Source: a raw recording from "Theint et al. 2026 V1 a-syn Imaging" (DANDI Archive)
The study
The authors inject alpha-synuclein pre-formed fibrils, which seed aggregates, or a control solution into primary visual cortex (V1) of Thy1-jRGECO1a mice, image them awake through a cranial window over the following months, and ask how cortical alpha-synuclein pathology affects spontaneous and visually evoked activity.

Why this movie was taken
It is one of many recordings made to compare activity across mice and times. Mouse 342, awake and head-fixed, is viewing gratings 2 months after injection; the file does not say which injection it received. Two-photon imaging in upper layers of V1; jRGECO1a brightens in neurons and their processes when they fire and does not report aggregates. Left: fluorescence, fixed contrast. Right: same field, dF/F above each pixel's 30th percentile, black 0% to white +96%, smoothed; faint flickering grain is photon noise. By protocol, gratings in one of 8 directions were shown to the opposite eye for 1 s, with 3 s of gray between; onsets and directions are not in the file. The clip is an excerpt, 0 to 59.6 s, 150 frames, each averaging 4 raw frames taken at 10 Hz (0.4 s per frame). Pixels 1.1 µm. Rigidly aligned; motion in depth and bleaching uncorrected.

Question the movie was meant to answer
Which neurons or processes in this field change in fluorescence while gratings are shown, when, and how strongly?

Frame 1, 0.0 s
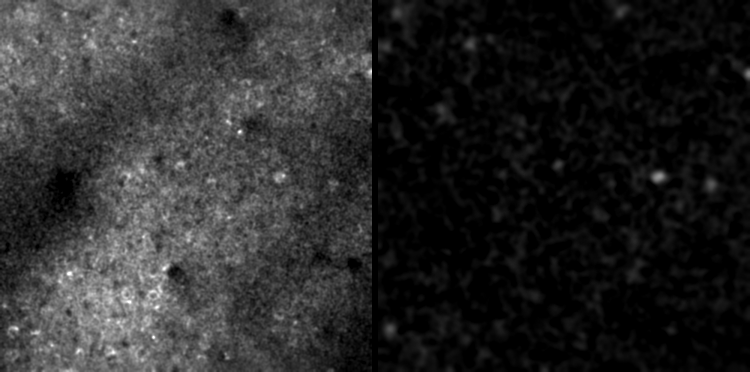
The system is a patch of upper-layer primary visual cortex in an awake mouse, where excitatory neurons, mainly pyramidal cells under the Thy1 promoter, carry jRGECO1a. When such a cell fires, calcium enters through voltage-gated channels, binds the sensor and brightens it; the signal then outlasts the spikes by some hundreds of milliseconds, so each frame reports recent firing. In mouse V1 generally, many of these cells prefer particular grating directions, so each stimulus should recruit only a subset. The experiment asks whether alpha-synuclein pathology alters that recruitment or the spontaneous firing around it; this mouse's injection is not known.

The fluorescence view shows small ring-shaped somata, clearest in the lower left, where sensor fills cytoplasm around a dimmer nucleus, set in a haze of dendrites and axons. The dark diagonal band and round gaps are probably blood vessels and their shadows.

Activity is sparse now. One compact, soma-sized source right of centre stands well above its own baseline, perhaps by half or more, while a few others, including one at the right edge, are weakly raised. The neuropil is near baseline, so there is no broad network event. With onsets unknown, this firing could be visually driven or spontaneous.

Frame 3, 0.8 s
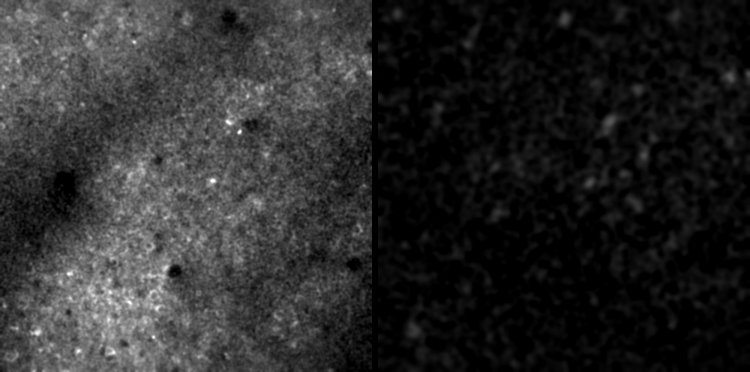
The network falls quieter still, and the brief firing seen at the start is already over. The soma-sized source right of centre has lost about two thirds of its extra fluorescence by 0.4 s and nearly all by 0.8 s. That pace is ordinary for this sensor: in Thy1-jRGECO1a mice its half-decay after a visual response is only about 0.11 to 0.18 s [PMC6181368], so most of the signal from a short burst of spikes is gone within one of these 0.4 s frames. The cell body also disappears from the fluorescence view because this neuron is barely brighter than the surrounding neuropil unless calcium is bound to its sensor.

The small constant puncta and the vessel gaps stay in place, and the puncta keep their contrast, so the tissue has not moved enough to swap one set of cells for another; a slight shift in depth cannot be excluded. The faint rises now scattered across the upper right and centre, together with a compact soma in the centre that gains contrast, are probably weak firing. No strong, coordinated visual response is evident.

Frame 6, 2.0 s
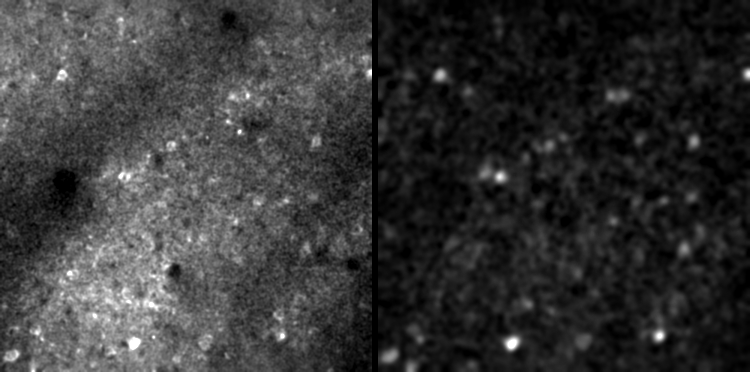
The network fires its first shared volley. Between 0.8 and 1.2 s the neuropil and separate somata rise together, and by 1.6 s fluorescence is about 7 to 15% up in every part of the field, so many local axons and dendrites are active at once. jRGECO1a brightens in a soma beyond the dark band at upper left, one right of centre, one at the right and one in the lower left corner; all but the upper-left one, strong from the outset, gain further by 1.6 s, the strongest nearing the +96% ceiling.

A second set follows. By 2.0 s the right-of-centre cell has fallen close to baseline and the corner cell has halved, while a bottom-centre soma jumps from baseline to near the ceiling within one frame, the lower-right soma that began at 1.6 s peaks, and a pair beside the large vessel gap at left joins. The upper-left cell stays raised for all three frames.

A shared onset with cell-specific timing fits synaptic drive from a grating recruiting direction-tuned neurons at different phases of its drift, but a spontaneous or arousal-linked volley would look similar. The fast switching matches the sensor's quick decay.

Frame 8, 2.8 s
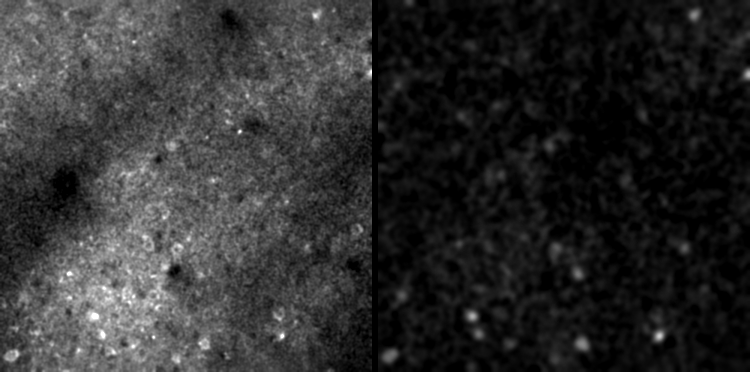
The volley of activity is subsiding as a smaller, different set of neurons brightens. The upper-left soma and the pair beside the vessel gap dim at 2.4 s and are near baseline by 2.8 s, which fits calcium being cleared and leaving jRGECO1a after spiking stops. The neuropil haze falls by more than half at 2.4 s, so the local dendrites and axons quieten along with the somata. Meanwhile two neighbouring cells in the lower left, a ring-shaped soma near bottom centre and one at upper right rise over both frames, none reaching the earlier peaks.

The somata that drop out of the fluorescence view are those whose sensor has just lost its calcium, and the newly visible rings are those now firing; the vessel gaps and constant puncta do not shift with them. The lower-right and corner cells dip at 2.4 s and then partly recover, probably from renewed spiking, and the right-edge source stays raised throughout. These late, unsynchronised cells look more like ongoing or delayed firing than part of the shared volley.

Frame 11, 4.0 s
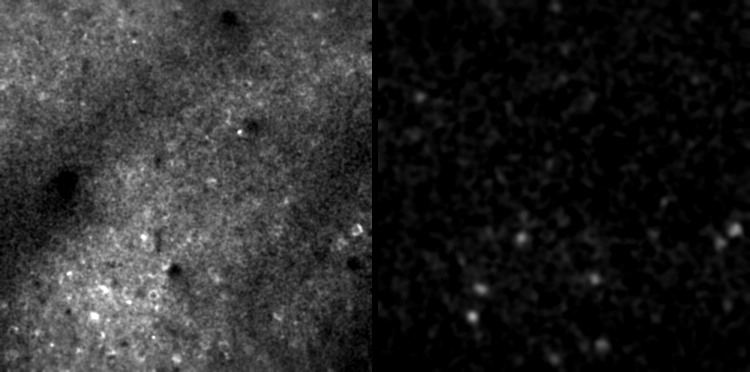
Active neurons keep turning over, with no shared onset across the field. The clearest case is a ring-shaped soma just left of the lower vessel gap: it rises to roughly +60% at 3.2 s, falls to about +40% at 3.6 s and is near baseline by 4.0 s, while its ring stays faintly visible. A fast rise and graded decay fit a brief burst of spikes followed by calcium leaving jRGECO1a.

Near the right edge, a ring-shaped soma present throughout brightens most at 4.0 s beside a dimmer neighbour, good evidence of new firing. The two neighbouring lower-left cells trade brightness from frame to frame, which suggests separate firing. The corner and lower-right cells drop at 3.2 s and the long-raised right-edge source at 3.6 s, each within one frame, as expected of a sensor that clears in a few tenths of a second.

Neuropil, slightly raised at 3.2 to 3.6 s, is low again, so these scattered cells are firing without a broad visual response.

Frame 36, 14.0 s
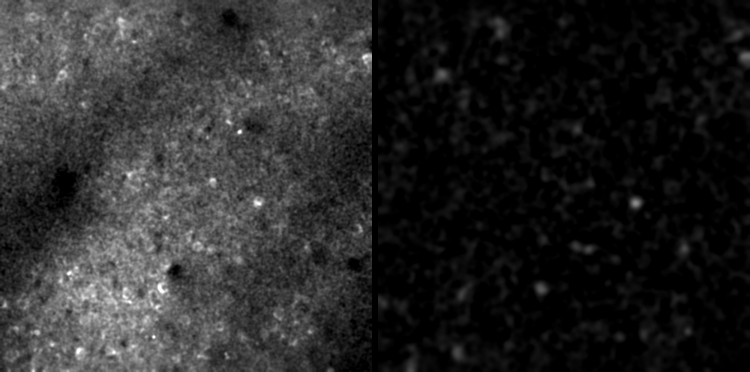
The network settles into a rhythm: neurons and neuropil rise together at about 5.2, 9.2 to 9.6 and 13.2 to 13.6 s and fall back within about a second. Counting the volley at 1.2 s, four shared onsets lie 4 s apart, which is the trial period, so gratings probably drive them.

Each volley recruits a different mixture of cells. At 5.2 s the right-edge ring, a lower-left soma, the right-of-centre soma, the lower-right soma and the corner cell reach about 60 to 75%. At 9.6 s the upper-left soma leads at about +86%, with a lower-left ring, the lower-right soma and the cell beside the large left vessel gap. At 13.2 s the right-of-centre soma reaches about +80% with a ring above and right of the lower vessel gap and a lower-left pair; a cell left of that gap peaks at 13.6 s, and nearly all are lower by 14.0 s. Such changing membership is what direction-tuned neurons would give if direction changed between trials.

Other cells ignore the rhythm. A left-edge soma peaks at 11.2 s, a cell at the right edge flickers at 8.0, 10.4 and 12.0 s, and the right-edge ring is raised again from 12.4 to 13.2 s, probably spontaneous firing.

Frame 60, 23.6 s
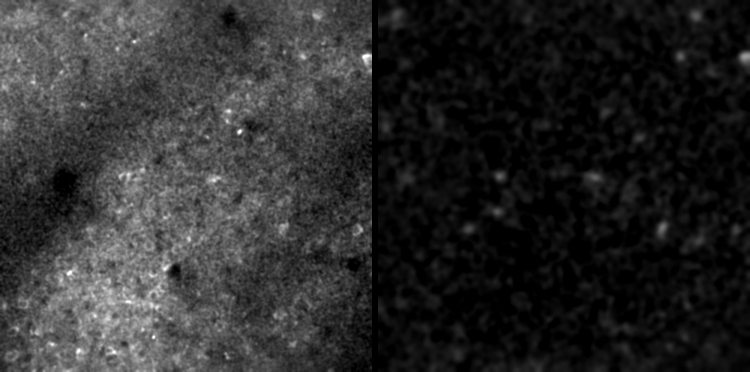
Volleys continue on the 4 s beat, and the one at 21.2 s is the most widespread so far. Neuropil ramps up from 16 s to a shared rise at 17.2 to 18.0 s with the corner and upper-left cells. At 21.2 to 21.6 s many somata brighten together: the corner cell, the upper-left and right-of-centre cells and a lower-right cluster, with fluorescence 9 to 22% up across the field. The clearest cell is a ring-shaped soma above the lower vessel gap: raised beside a neighbour at 20.0 to 20.4 s and lower at 20.8 s, it sits at or near the +96% ceiling from 21.2 to 22.0 s, then falls steeply by 22.4 s to near baseline. Rapid loading and clearance of calcium, probably after a burst of spikes, gives good evidence of firing. The fall in neuropil at 22.0 s is the end of the shared drive, about a second after its onset, as a 1 s grating would produce.

Firing off the beat is also strong. The right-edge ring nears the ceiling at 14.8 to 15.2 s and dims over the next two frames with few partners. At 19.2 to 19.6 s neuropil rises with a set of somata unlike those at 17.2 or 21.2 s, an extra network event that may be spontaneous or arousal-linked.

At 23.6 s few somata are raised, chiefly one at the right edge.

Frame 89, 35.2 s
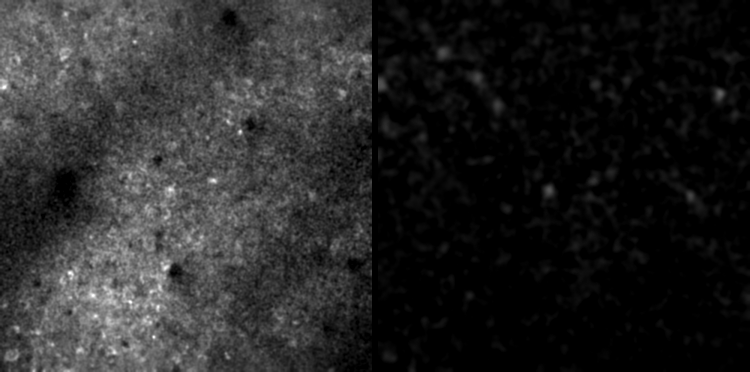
Three volleys pass through the network on the 4 s beat, at 25.2 to 26.0, 29.2 to 30.0 and 33.2 to 33.6 s, with quiet between them. In the first, the lower-right, right-of-centre, upper-left and corner cells brighten by 25.2 s, the ring above the lower vessel gap joins at 25.6 s, and a central soma peaks last, at the ceiling by 26.0 s. The second raises neuropil but few somata besides the corner cell. In the third, a cell at upper right, several around the upper centre and the neuropil rise together, and the bottom-centre soma that fired at 2.0 s returns at 33.6 to 34.0 s.

The corner cell nears or reaches the ceiling in all three and clears each time. With 17.2 and 21.2 s it has answered five successive trials, so gratings probably drive it and its direction tuning is broad.

After the first two volleys neuropil falls below its usual level, most at 30.4 to 30.8 s, by 6 to 7%. The small constant puncta do not dim, so this is less calcium signal rather than lost light or focus, perhaps suppression after the response.

Beyond the dark band a different trio brightens at 34.8 s after the last neuropil rise, probably firing on its own. Activity is low by 35.2 s.

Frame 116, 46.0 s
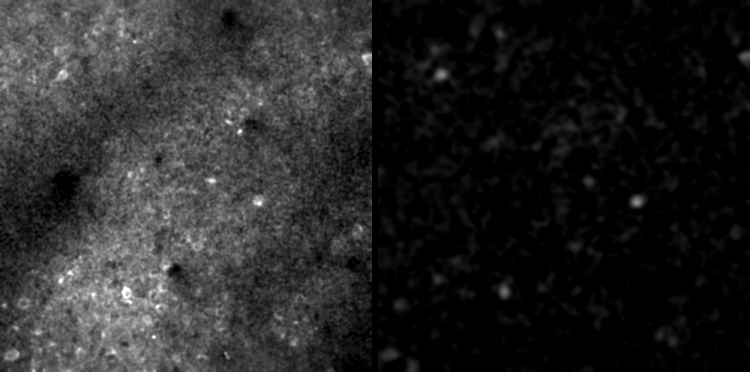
Neurons answer three more beats, weakly near 36.8 s and strongly at 41.2 and 45.2 s. At 41.2 to 41.6 s neuropil rises across the field with the corner cell, the upper-left and left-edge somata, and then the ring above the lower vessel gap, which nearly saturates at 41.6 s and is still high at 42.0 s. The lower-left ring, the central soma and the cell beside the large left vessel gap join, as they did at 9.6 s. At 45.2 s the right-of-centre soma, the corner cell, an upper-centre cell, the central soma and lower-left cells brighten; the right-of-centre cell and one lower-left cell were partners at 13.2 s. So two trial patterns have partly recurred 32 s, or eight trials, later, which suggests a repeating sequence of directions and tuned cells.

Between beats, the soma beside the left vessel gap brightens at 43.6 s, saturates at 44.0 s and dims through 44.8 s, while cells around the upper vessel gap peak at 44.4 to 44.8 s. This passage from group to group is off the beat and may be spontaneous; so may a smaller group at 40.4 s.

At 42.4 to 42.8 s neuropil falls 6 to 9% below baseline, again after a strong volley and without any shift of vessels or puncta. By 46.0 s the last set is dimming.

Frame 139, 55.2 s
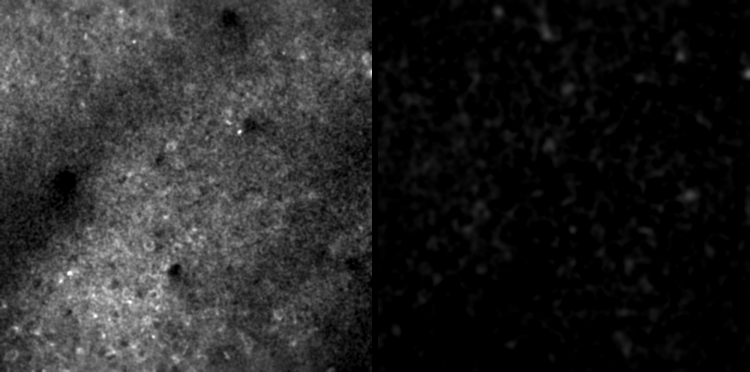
The network keeps the 4 s beat with two modest volleys, at 49.2 and 53.2 s, and fires off the beat as well. At 48.0 s the soma beside the large left vessel gap and several cells at upper right and the left edge brighten for a frame or two, before the expected trial response. At 49.2 to 50.0 s the corner cell nears the ceiling with weak neuropil and the upper-left cell. The faint source at 51.6 s is a neighbour just above the corner cell, which is itself at baseline. At 52.4 s the left-gap soma and neuropil in the lower left rise again.

At 53.2 s somata near the upper centre, right of centre, above the lower vessel gap and near the bottom brighten together, and all four strengthen in place by 53.6 s, so spikes driven by shared synaptic input are the likely cause. The first three also fired together at 21.2 to 21.6 s, eight trials earlier. The corner cell, near saturation then, stays silent now, so response to what may be the same grating varies from trial to trial.

By 54.4 s all are near baseline; their somata fade from view because calcium has left the sensor. Little stands out at 55.2 s.

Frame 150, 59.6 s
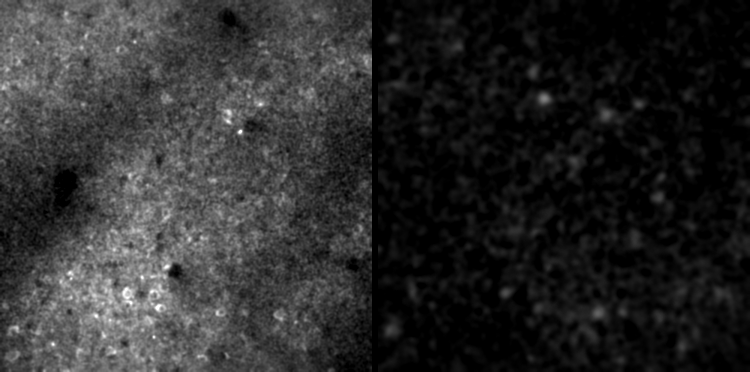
Neurons fire in one more volley on the 4 s beat, the broadest in this stretch, before the network quiets. A ring near the right edge and a central pair are briefly active at 56.0 s, off the beat, and one lower-right cell is already raised at 56.8 s. By 57.2 to 57.6 s the corner cell saturates and the ring above the lower vessel gap, several lower-right and lower-left cells and the neuropil are raised, which suggests shared synaptic drive. By 58.0 s neuropil has fallen, yet a central soma and the vessel-gap ring's neighbour have brightened further, which points to cell-specific firing.

The volley at 25.2 to 26.0 s, eight trials earlier, had the corner, lower-right and vessel-gap cells in common, and the central soma was late then too. That return of both members and order fits the same grating direction being shown again. The corner cell has now answered most trials strongly, so it follows the 4 s beat and no longer interval.

It falls to about +10% by 58.8 s with its ring still visible, fitting calcium clearance. Neuropil drops up to 9% below baseline at 58.4 to 58.8 s, as after earlier strong volleys, probably reduced activity. Only a few weakly raised cells remain at 59.6 s.

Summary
Excitatory neurons in upper-layer V1 convert spikes into calcium entry, which brightens jRGECO1a in somata and neuropil and fades within a few tenths of a second of the last spikes. From the start, somata and neuropil rise together about every 4 s, near 1.2, 5.2, 9.2, 13.2, 17.2 s and so on to 57.2 s, and fall after roughly a second. Four seconds is the trial period and the dominant rhythm of the field. Two other mice viewing gratings also show it, while this mouse facing a black screen, recorded at 5 months, does not. These volleys are therefore probably responses to gratings, starting near 1 s in each 4 s cycle. Their strength varies, and the strongest come near 1.6, 21.2, 41.2 and 45.2 s.

Each volley recruits a different subset. The ring above the lower vessel gap responds near 5.2, 9.6, 21.6, 25.6, 41.6, 53.6 and 57.6 s, weakly near 37 s, and little otherwise. Further groups fire off the beat, for instance at 19.2, 44.0, 48.0 and 52.4 s, perhaps spontaneously. Cells that seem to vanish have lost their calcium signal; vessel gaps and constant puncta hold their places throughout, so depth motion is at most slight.

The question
Largely answered for which, when and how strongly; stimulus identity is still missing. The lower-left corner cell exceeds +50% in 11 of 15 trials, often at the +96% ceiling. The vessel-gap ring nears or reaches the ceiling at 21.6 and 41.6 s. The upper-left, lower-right and right-of-centre somata respond in many trials, at up to about 80 to 90%. The soma beside the large left vessel gap saturates at 44.0 s, off the beat. Field fluorescence, mostly neuropil, rises by up to about 15%. Peaks at the ceiling are underestimates. Onsets and directions are not in the file, so tuning can only be inferred, and one mouse with unknown injection cannot show an effect of pathology.

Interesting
First, the pattern of active cells repeats after eight trials, 32 s (mean correlation 0.34, against about -0.2 to 0.1 at other spacings), and more weakly after four. This fits eight directions shown in a fixed order, with opposite directions four trials apart. One lower-left ring answers gratings only at 9.6 and 41.6 s, as a direction-selective cell would, and another lower-left cell mainly at 13.2 and 45.2 s; the vessel-gap ring's 16 s repeats look orientation-tuned. Confidence is high for the repeat and moderate for the cause. The stimulus log would test it.

Second, the same cell can differ between matching trials: the corner cell nearly saturates at 21.2 s and is silent at 53.2 s. State or adaptation might explain it; confidence is low. Pupil and running records would help.

Third, after strong volleys neuropil falls below baseline, by up to 9% at 42.8 and 58.8 s, while the constant puncta, probably sensor held in lysosomes as known in these mouse lines [PMC6181368], keep their brightness. Lost light or focus is therefore unlikely, and suppression after the response is possible. Confidence is moderate for the fall and low for its cause. Recording responses with inhibitory neurons labelled would help.

